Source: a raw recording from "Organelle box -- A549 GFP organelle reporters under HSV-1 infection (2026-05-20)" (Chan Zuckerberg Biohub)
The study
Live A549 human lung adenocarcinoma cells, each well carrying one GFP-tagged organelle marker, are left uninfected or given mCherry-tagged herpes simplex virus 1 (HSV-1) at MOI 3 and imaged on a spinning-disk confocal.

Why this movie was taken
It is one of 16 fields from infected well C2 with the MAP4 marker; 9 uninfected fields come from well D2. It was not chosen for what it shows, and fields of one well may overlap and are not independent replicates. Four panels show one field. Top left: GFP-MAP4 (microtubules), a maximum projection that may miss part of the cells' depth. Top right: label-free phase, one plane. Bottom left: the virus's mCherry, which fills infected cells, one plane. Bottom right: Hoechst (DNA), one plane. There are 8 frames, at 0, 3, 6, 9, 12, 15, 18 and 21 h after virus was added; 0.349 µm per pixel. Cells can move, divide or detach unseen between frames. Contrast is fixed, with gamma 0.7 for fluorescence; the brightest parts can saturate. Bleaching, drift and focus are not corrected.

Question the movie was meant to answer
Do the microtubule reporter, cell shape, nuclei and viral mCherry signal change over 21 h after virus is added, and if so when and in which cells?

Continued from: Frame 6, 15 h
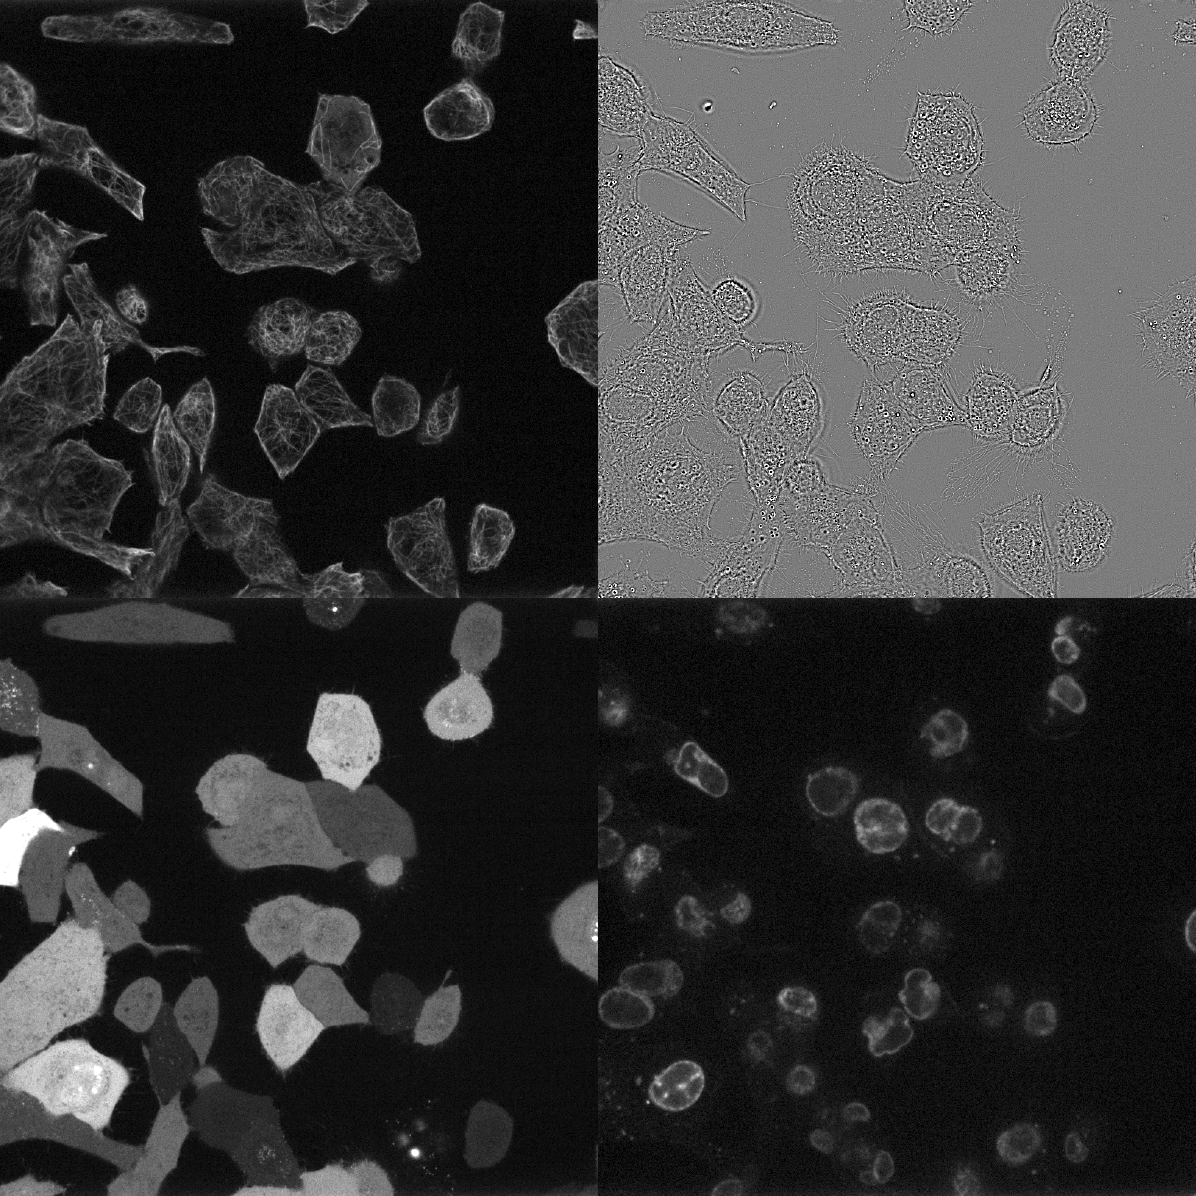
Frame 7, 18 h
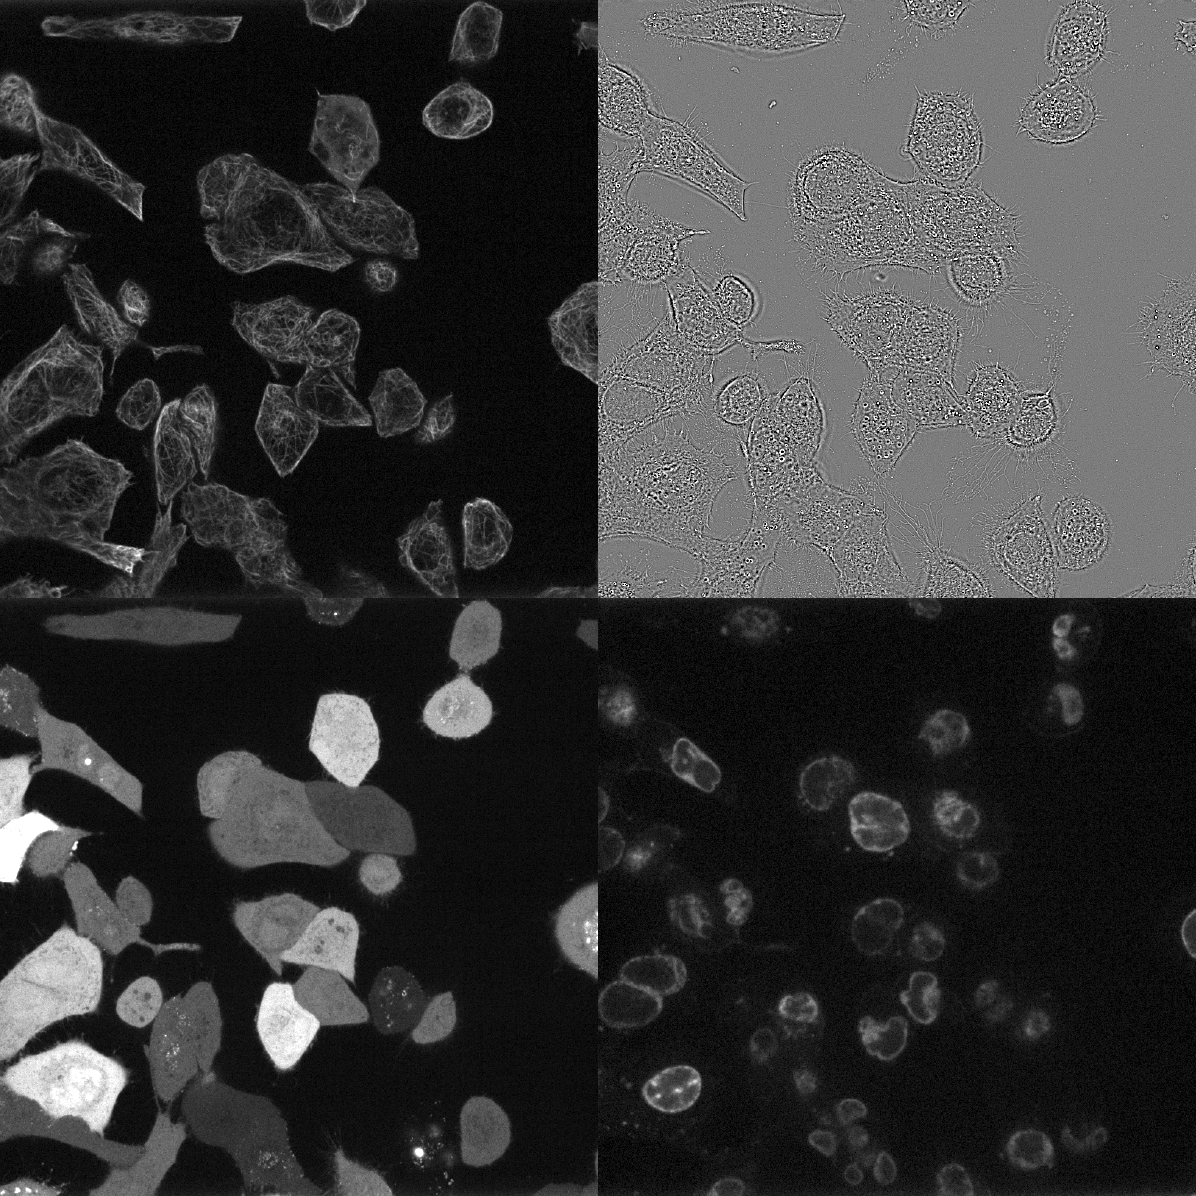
Most infected cells are still holding together while mCherry builds at different rates in each. The pair below the island that matched at 15 h has diverged again: the right-hand cell brightens well above its neighbour and a sharp border returns, so cytoplasmic mixing there is now unlikely. The island's rounded cell can also be told apart from its neighbour again.

The best fusion candidate is now two spindle cells at lower left. At 15 h one was clearly dimmer; now they share nearly even mCherry and their MAP4 arrays adjoin in one notched body. Earlier matches later separated, so this needs the next frame.

Several positive cells contain larger mCherry-excluding holes, probably vacuoles, suggesting stress. A left-edge cell contracts from an elongated to a compact shape, while the island's small spiky cell rounds up and shows more MAP4, so its array was not irreversibly lost. Elsewhere filaments persist, except in the isolated cell, where MAP4 remains largely diffuse with only short curved remnants. Marginated chromatin remains common. The lower-right cell still shows only mCherry puncta without cytoplasmic fill, yet it narrows too.

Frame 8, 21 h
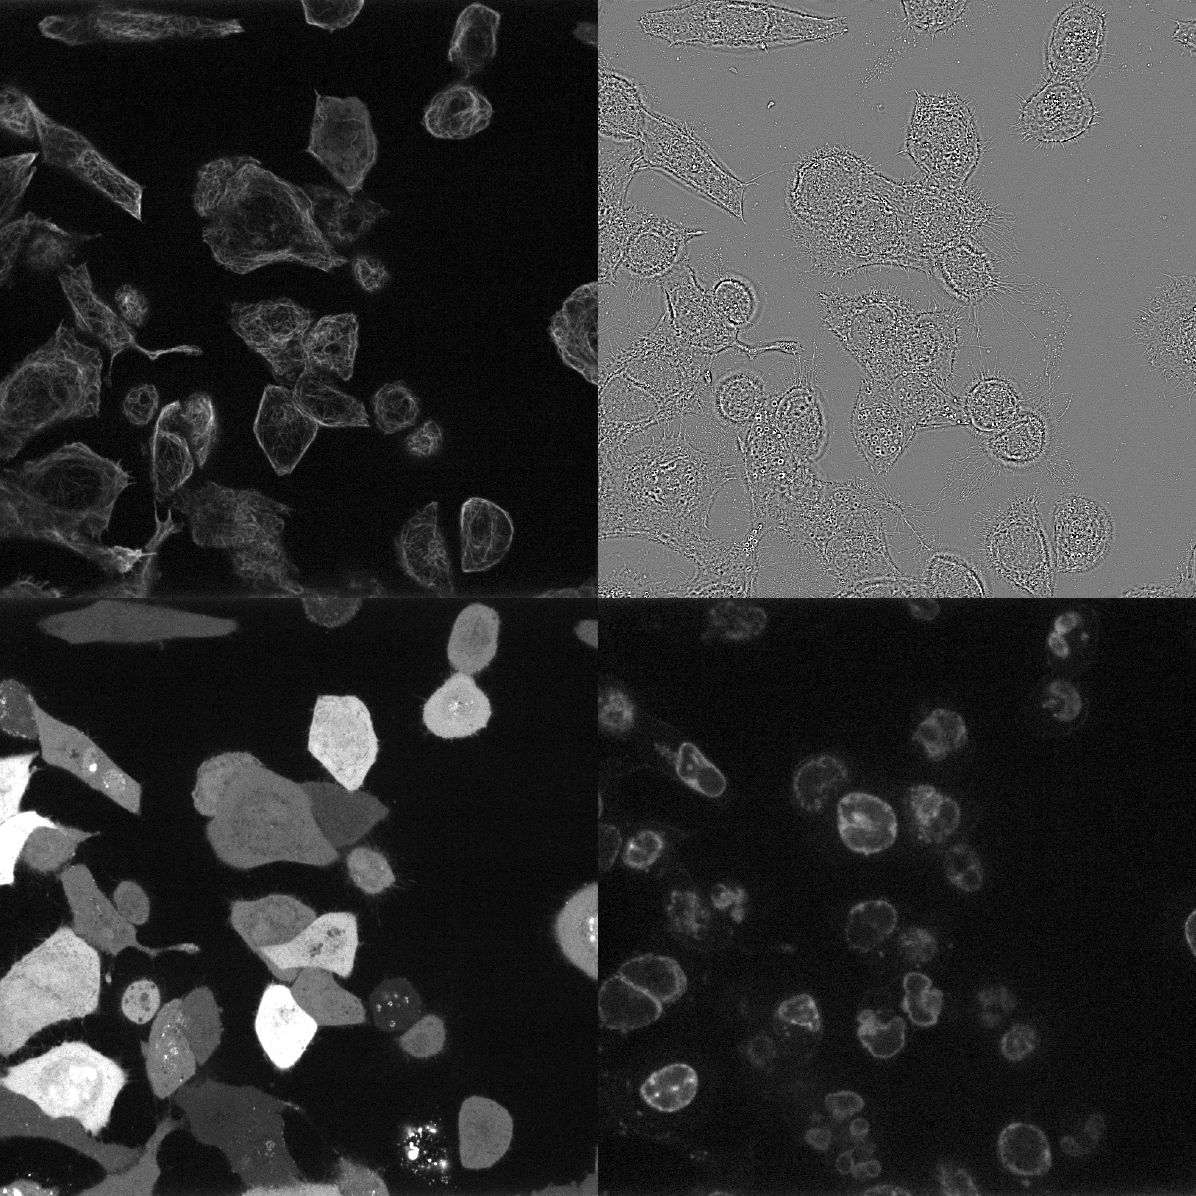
Infected cells are mostly holding a late plateau: mCherry changes little in most of them, while contraction continues cell by cell. The two lower-left spindle cells, last frame's best fusion candidate, now show different mCherry levels across a sharp border, so they probably kept separate cytoplasms. Two overlapping cells at the bottom have nearly even mCherry and no clear MAP4 seam, but phase still shows arc-like edges between them. No fusion is established in this field.

The island's dim right-hand cell has retracted to a point, leaving fibres along its former edge, and its MAP4 array is much reduced. The dim cell at the island's lower right and its spindle neighbour have both rounded, again showing that reporter level does not predict shape loss. Below the island, a bright cell has instead pushed a wedge across its neighbour, so some late-infected cells can still remodel their edges.

The lower-right cell lacking cytoplasmic mCherry has gained many bright puncta, possibly engulfed debris or lysosomal material. Its clear Hoechst rim persists, so it is probably infected.

Filament networks and marginated chromatin persist in many cells. In most cells microtubules have reorganised rather than disappeared; the isolated cell, diffuse since 9 h, is the exception. Uninfected fields instead close into a filament-rich sheet with mottled nuclei by 21 h, so the contraction, chromatin change and diffuse MAP4 go with the infected well.

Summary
Incoming HSV-1 uses the host's microtubules to reach the nucleus (known from other work), then turns the nucleus over to viral transcription and replication. At 0 h no A549 cell expressed mCherry, and most were spread in flat islands. By 3 h cells were retracting across the field, while only three showed faint mCherry. About a dozen were clearly positive at 6 h, most at 9 h and nearly all at 15 h, so each cell ran its infection on its own clock. Hoechst moved to nuclear rims around dark interiors in one early cell by 3 h, in several by 6 h and in many by 12 h, probably as replication compartments pushed chromatin outward. MAP4 arrays lost central foci or radial order and formed meshes, rim bundles and perinuclear loops; in one isolated cell heavy rim bundles gave way between 6 and 9 h to diffuse MAP4, which lasted to 21 h. From 15 to 21 h some cells rounded or retracted, others still remodelled their edges, and most levelled off in mCherry. Sharp borders returned between cells that had briefly matched, so no fusion was established.

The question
Yes, all four readouts change. Viral mCherry is clearest: absent at 0 h, three faint cells at 3 h, graded at 6 h, nearly universal by 15 h. Chromatin margination follows in many of the same cells (3 h in one, then 6 to 21 h). Shape changes by 3 h and includes mCherry-negative cells; late rounding (15 to 21 h) also fails to track reporter level. MAP4 filaments reorganise from 3 to 6 h onward and mostly persist, with one clear switch to diffuse MAP4. Uninfected fields, all from one other well, did the opposite: their sheets stayed joined and nearly closed by 21 h, nuclei stayed mottled without dark interiors, mitoses continued and MAP4 stayed filamentous. Retraction, margination and diffuse MAP4 recur in another infected field of the same well. The changes therefore go with infection rather than imaging, but one well per condition cannot exclude an inoculum effect. MAP4 dimming is not evidence of infection: GFP also fell by about half in an uninfected field, and several control frames were out of focus. Gaps of 3 h blur the order of events within a cell.

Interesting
1. One isolated cell passed from rim bundles (3 to 6 h) to diffuse MAP4 (9 to 21 h), and a cell in another infected field did the same between 6 and 9 h, while brighter mCherry cells kept filaments. ICP0 can bundle and then dismantle microtubules in Vero cells (PMC2882321), but why so few cells do it here is unknown; MAP4 might also simply detach. Sure of the switch, unsure of the cause. Test: image tubulin with MAP4 at short intervals, with wild-type and ICP0 RING-mutant virus.

2. Early onset did not predict final mCherry. The island's upper cell led at 6 h but was overtaken by a cell below the island that was undetectable then and saturated at 21 h. Host or viral limits on synthesis may set the plateau, though thickness and the single plane matter. Fairly sure of the pattern. Test: track integrated mCherry through full stacks with viral genome counts.

3. One lower-right cell accumulated bright mCherry puncta without cytoplasmic fill (12 to 21 h), yet had a Hoechst rim from 15 h. It may be infected with poor reporter expression, and may also have engulfed neighbours' debris. Unsure. Test: stain for lysosomes and the viral protein ICP8, or co-culture with labelled debris.

4. Cells contracted before or without detectable mCherry, and one later re-spread by 12 h. Uninfected sheets did not contract, so entry, early viral proteins, secreted signals or the inoculum are likelier than shared handling. Test: compare mock inoculum, UV-inactivated virus and conditioned medium at short intervals.

